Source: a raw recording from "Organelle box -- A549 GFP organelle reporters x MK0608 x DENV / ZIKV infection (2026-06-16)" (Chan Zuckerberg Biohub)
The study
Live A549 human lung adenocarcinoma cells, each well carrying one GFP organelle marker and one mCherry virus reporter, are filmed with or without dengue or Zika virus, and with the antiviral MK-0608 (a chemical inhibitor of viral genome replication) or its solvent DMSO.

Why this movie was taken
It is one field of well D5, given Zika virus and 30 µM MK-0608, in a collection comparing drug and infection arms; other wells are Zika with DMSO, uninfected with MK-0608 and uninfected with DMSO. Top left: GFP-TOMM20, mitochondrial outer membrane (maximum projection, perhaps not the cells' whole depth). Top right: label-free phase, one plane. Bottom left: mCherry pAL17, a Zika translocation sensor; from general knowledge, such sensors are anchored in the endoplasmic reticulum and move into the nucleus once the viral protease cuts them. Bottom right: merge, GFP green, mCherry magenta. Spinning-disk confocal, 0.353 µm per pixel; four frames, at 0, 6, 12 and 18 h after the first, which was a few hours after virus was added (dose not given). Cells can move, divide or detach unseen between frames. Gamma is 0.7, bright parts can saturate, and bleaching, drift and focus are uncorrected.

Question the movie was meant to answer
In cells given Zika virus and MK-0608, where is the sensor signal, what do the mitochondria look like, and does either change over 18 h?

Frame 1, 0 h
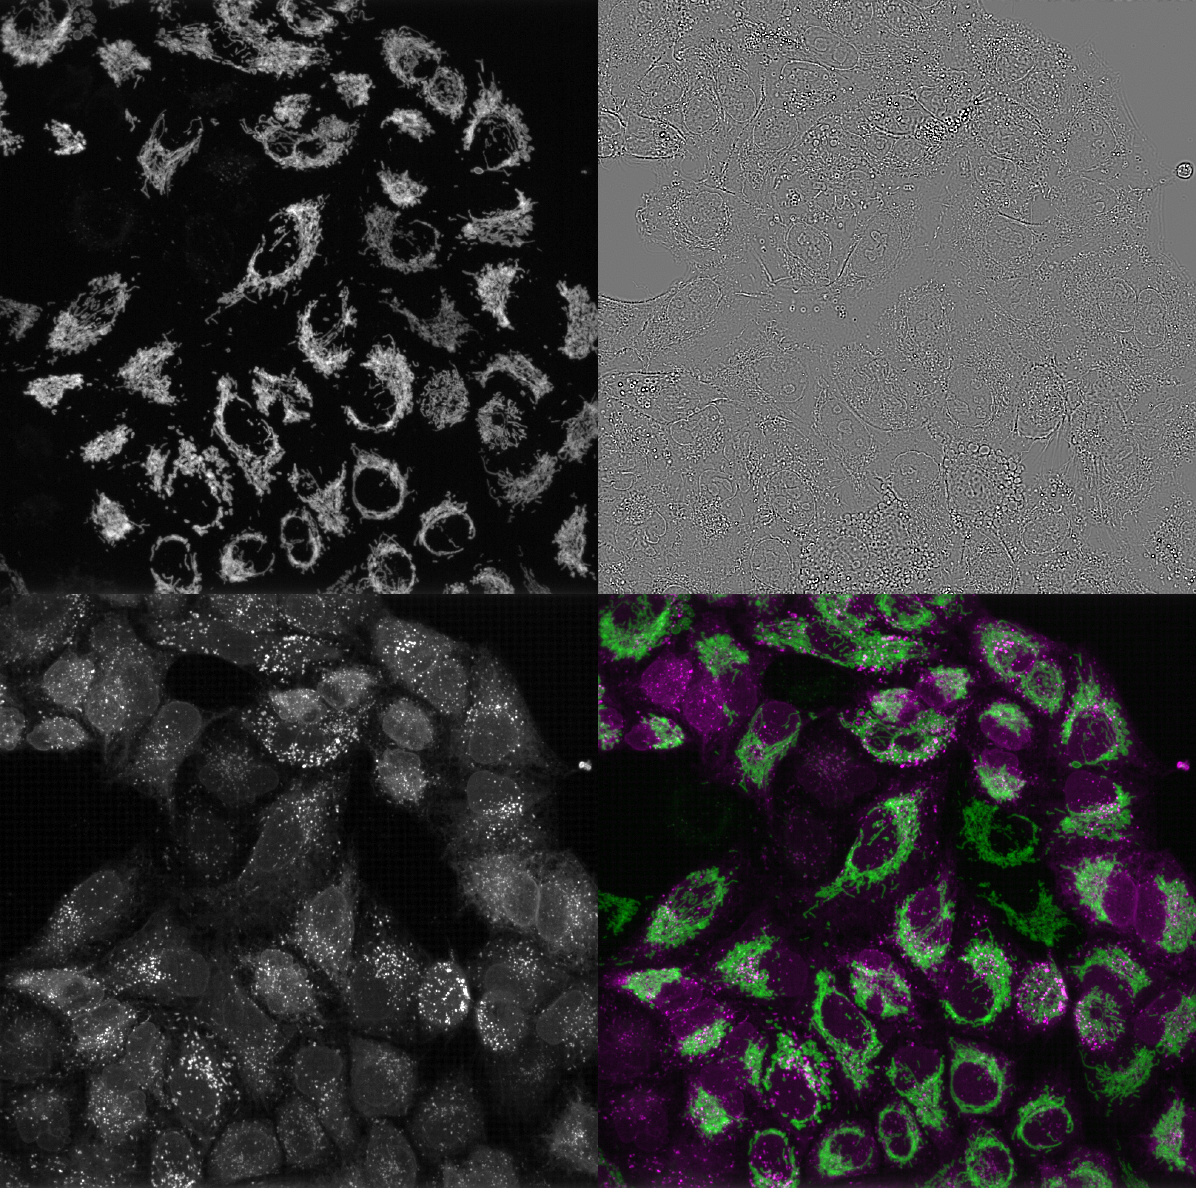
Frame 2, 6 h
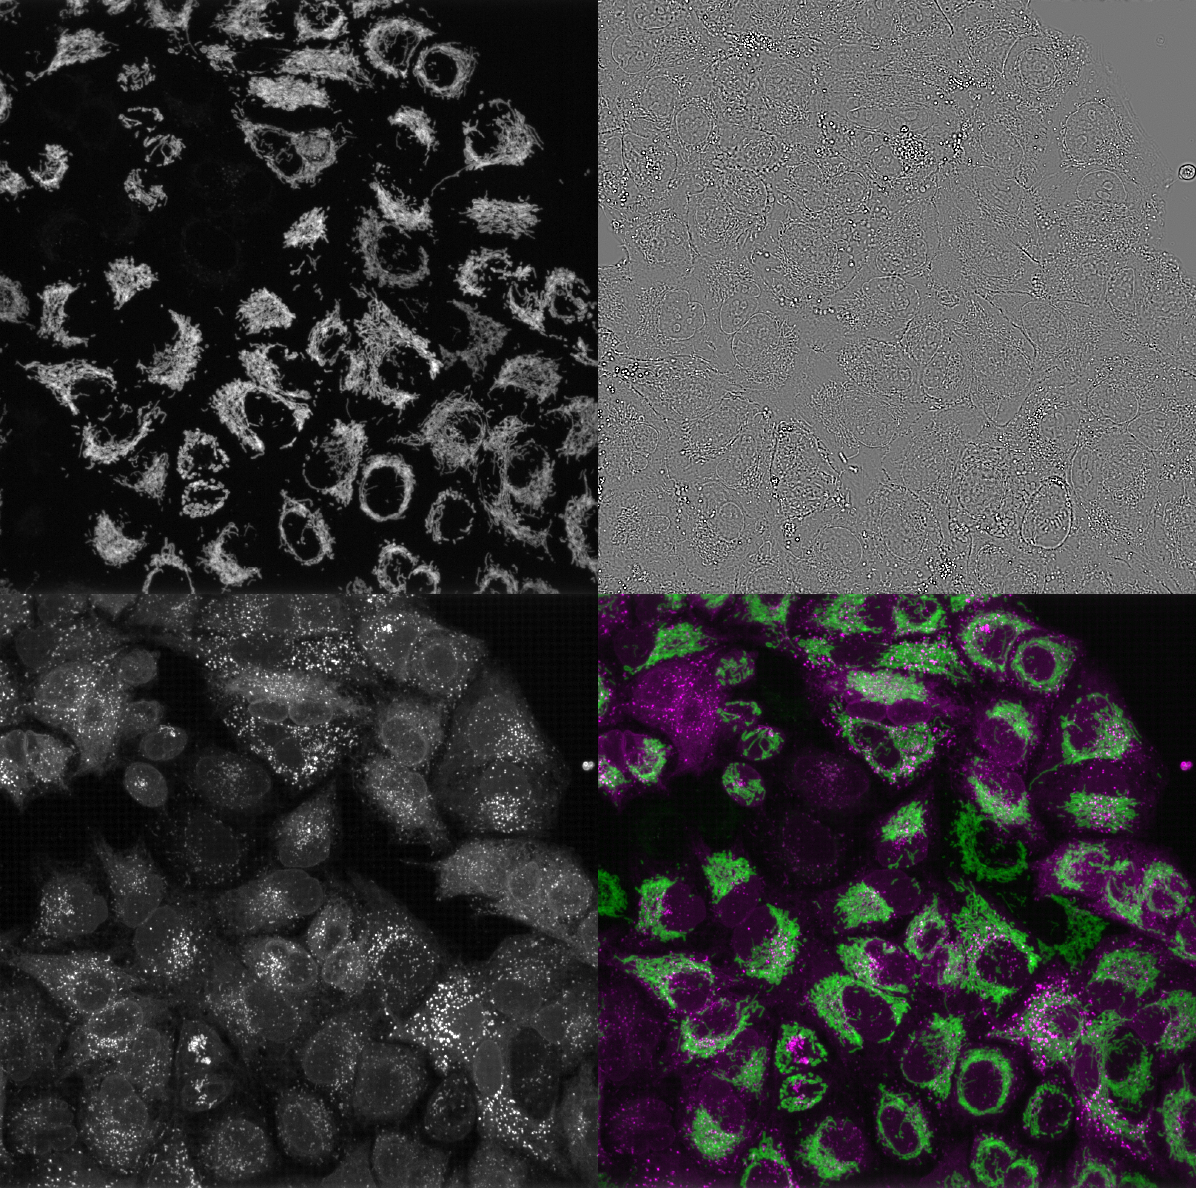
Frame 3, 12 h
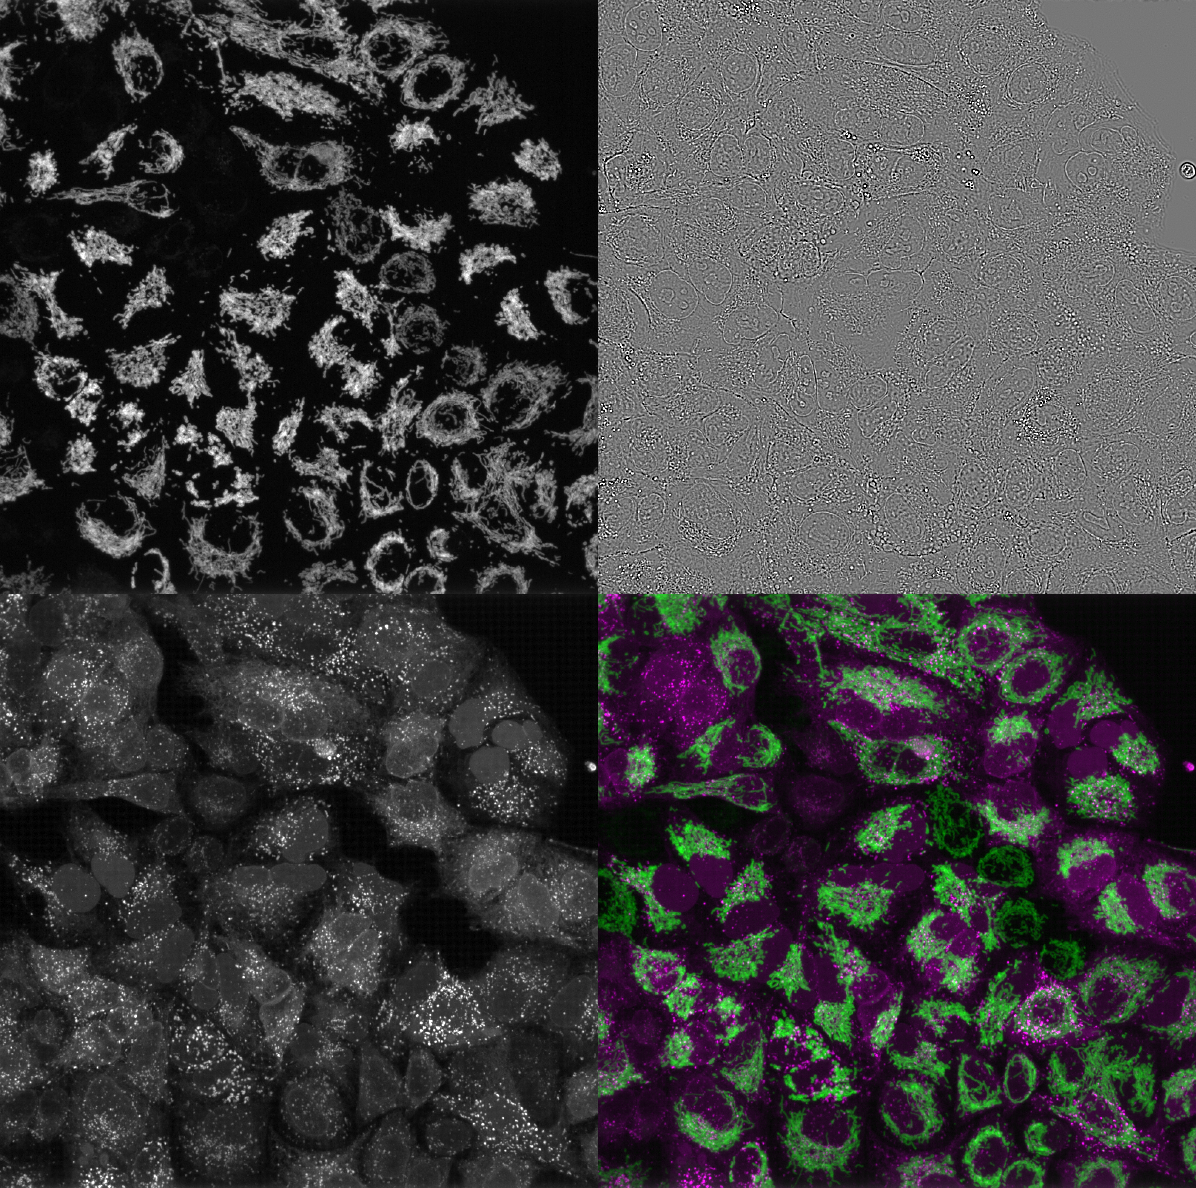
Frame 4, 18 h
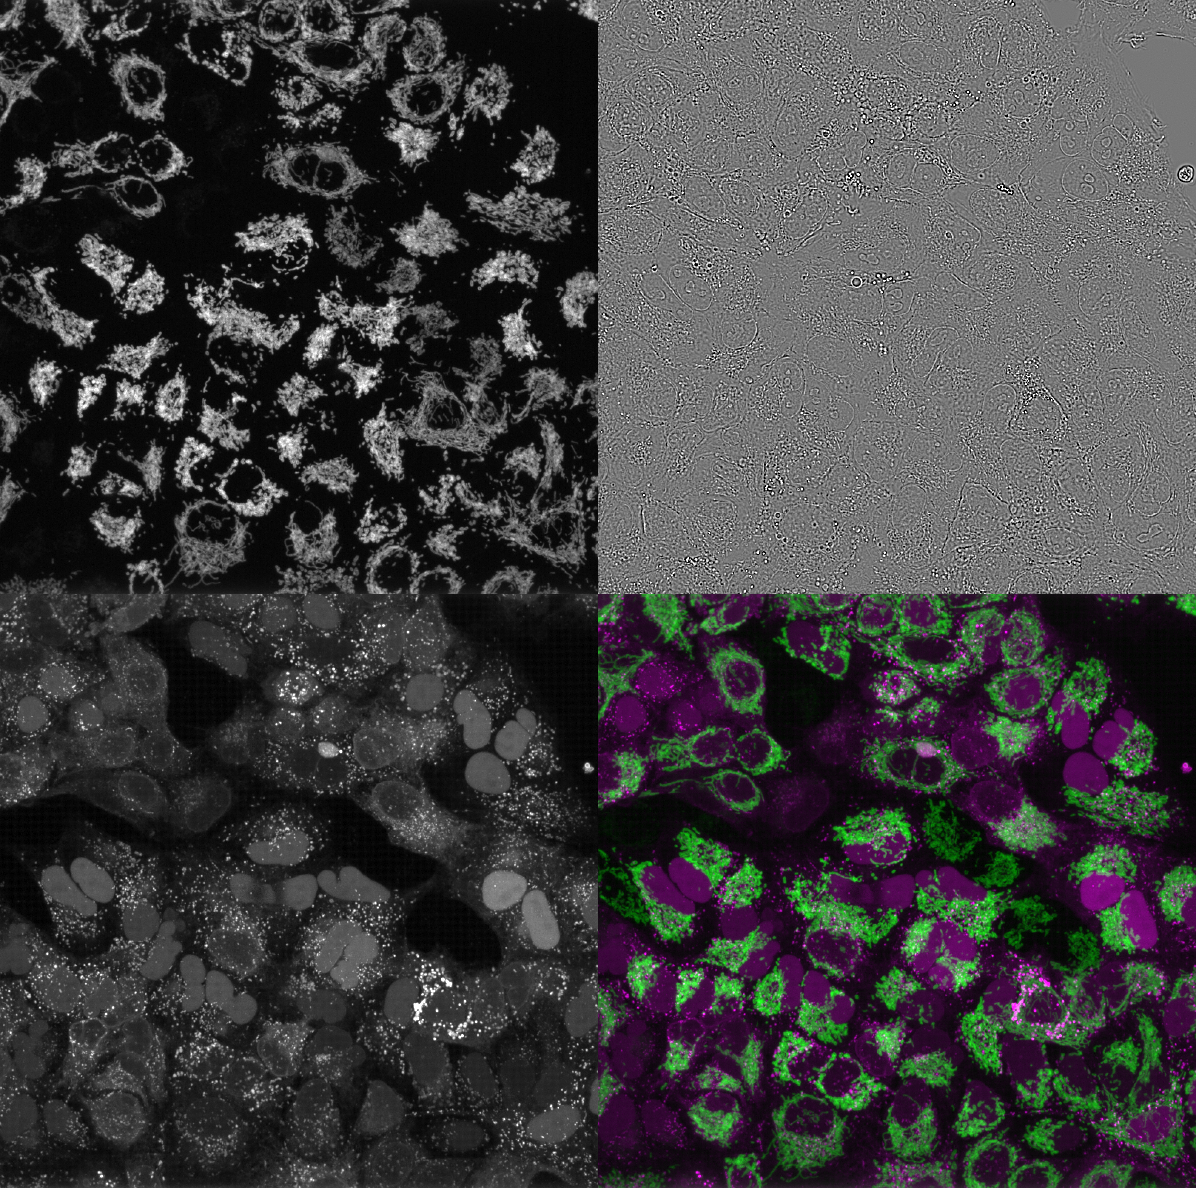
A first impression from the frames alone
Zika protease reporter enters nuclei despite 30 µM MK-0608, late and fairly abruptly. The sensor is mostly cytoplasmic at 0 and 6 h. It fills a minority of nuclei at 12 h and many at 18 h, while the cytoplasm around several nuclei dims, as expected if ER-anchored sensor is cut and moves. According to the notes, uninfected fields lack this and a DMSO Zika field reached a similar state about 6 h earlier. Three explanations compete: partial block of genome copying, protease slowly accumulating from translation of incoming genomes alone, or drug activation that lags or differs between cells. The second would mean the sensor can report infection without replication, which changes how the drug arm is read.

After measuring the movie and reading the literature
Zika sensor still fills nuclei despite antiviral
In one well given Zika virus plus the replication blocker MK-0608, a sensor thought to report the viral cutting enzyme still filled many nuclei, mostly 12 to 18 hours into filming and later than in one untreated infected well, which would fit a drug that slows the virus without fully stopping it.

The tests that would settle the cause are missing: viral RNA or protein, virus dose, drug timing, an uncuttable sensor and replicate wells. What follows is a confirmed pattern with an inferred cause.

Cells given Zika virus and 30 µM MK-0608 start with the mCherry sensor diffuse and speckled in the cytoplasm, and nuclei no brighter than their surroundings. At 12 h a few nuclei look faintly and evenly filled, though the strict measure scores none. By 18 h, 28 of 64 hand-marked nuclei exceed 1.5 times their surroundings and 14 of 64 exceed twice. The 7 clearest nuclei matched by hand gain 1.4- to 2.1-fold between 12 and 18 h. 'Abrupt' means only within one 6-hour gap.

Controls fit an infection signal. A second drug field fills at 18 h (15 regions, from none). Both Zika fields with solvent fill by 12 h (25 and 37 regions); in one of them 39 of 50 nuclei exceed 1.5. Two uninfected fields give at most one region at the main cut-off and 4 at the loosest. Some uninfected nuclei are moderately bright: 4 of 32 exceed 1.5, none exceeds 2. Saturation, focus, bleaching and drift do not explain the pattern. Projection could brighten a nucleus, but would have to do so only in infected fields; the stack is not available to check.

The drug field lags solvent by roughly one frame, within about 0 to 12 h. Not everything is weaker: this field at 18 h has as many filled regions as one solvent field at 12 h (28 and 25), and counted nuclei are about as bright. Contrast and cytoplasmic dimming are lower.

The simplest account is that the drug slows genome copying without abolishing it (about 60%, inference). In Vero cells its EC50 against Zika is 9.6 µM for virus yield and 20 µM for cell killing; against this, antigen was almost gone at 11 µM. A difference between wells, unrelated to the drug, remains open at about 15%, as does slow drug activation at 13%.

Protease from incoming genomes alone, the reader's most interesting option, is disfavoured. In yellow fever virus unable to replicate, such translation is modest and plateaus by 7 h; filling here mostly comes after 12 h of filming. It is not excluded.

The nearest paper I opened already showed a dengue protease sensor falling dose-dependently with a related nucleoside, and a similar live sensor is known to enter nuclei from about 8 h of dengue infection. What is left as new is per-nucleus timing for Zika under this drug, in one well. The practical point is limited to that well: it should not be treated as sensor-negative.

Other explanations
1) Well-to-well difference in virus dose, density or position, so the delay is not a drug effect: about 15%. Cannot be tested with one well per arm.
2) Drug activation lags or drug was added late, letting early replication escape: about 13%. For: cells differ; drug timing is not recorded. Against: in Vero, addition could wait until ~10 h after infection without much loss of potency. Overlaps with incomplete block.
3) Protease made only from incoming genomes, without replication: about 7%. For: incoming yellow fever genomes are translated without copying, and cut sensor can accumulate. Against: that output was modest and plateaued by 7 h, while filling here is mostly after 12 h of filming and counted nuclei are about as bright as in DMSO at 12 h. It would probably need a high virus dose, which is not recorded.
4) Non-specific nuclear signal (toxicity, stress, division, projection, focus, display): about 5% as the main cause. 4 of 32 nuclei in an uninfected drug field exceed 1.5, but 0 of 32 exceed 2, against 14 of 64 in this movie.

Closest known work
Nearest: PMC5697845 (opened at passages). Dengue NS3-protease biosensor cells; 2'-C-methyladenosine, a related nucleoside, lowered the readout dose-dependently at 24 h. Same: protease-triggered sensor with a 2'-C-methyl nucleoside giving graded reduction. Differs: dengue, bulk endpoint readout, no single-cell timing. Left as new: only the live, per-nucleus timing of a Zika sensor under MK-0608, in one well.
PMC9640912 (opened at passages): ER-anchored reporter released to the nucleus in live dengue infection, from ~8 h, half-maximum ~14 h, none in mock. Same: sensor logic. Differs: dengue, U2OS, no drug arm in the passages read.
PMC4862633 (opened at passages): 7DMA potency and time of addition against Zika. Same: drug and virus. Differs: Vero cells and mice, no live sensor.
PMC7157815 (opened at passages): replication-defective yellow fever reporter for incoming-genome translation, plateau by 7 h. Same: asks about protein made without replication. Differs: virus, luciferase.

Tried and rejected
Two earlier segmenters were set aside: the first outlined puncta-rich cytoplasm in every condition, the second missed touching nuclei. The texture measure was kept because it finds obvious nuclei in DMSO fields and almost none in uninfected ones; it under-counts weak nuclei at 12 h. Hand ring values in a check were contaminated by neighbours and background, so only nuclear intensities are used; a check repeats the test with nuclei and background masked from the ring, but its points are hand-chosen, unblinded and cover four frames only, and a few points lie off nuclei, so its fractions are approximate. After rechecking I withdrew two statements from my first draft: that drug fields at 18 h lie at or below DMSO at 12 h on every measure, and that the nuclear signal itself is weaker with drug. A folder 'other9' was processed in checks without my opening that movie; it is not used. TOMM20 was viewed but not measured, so no claim is made on mitochondria. D5_11, D5_0, C5_8 and B5_4 were not opened (limit of five).

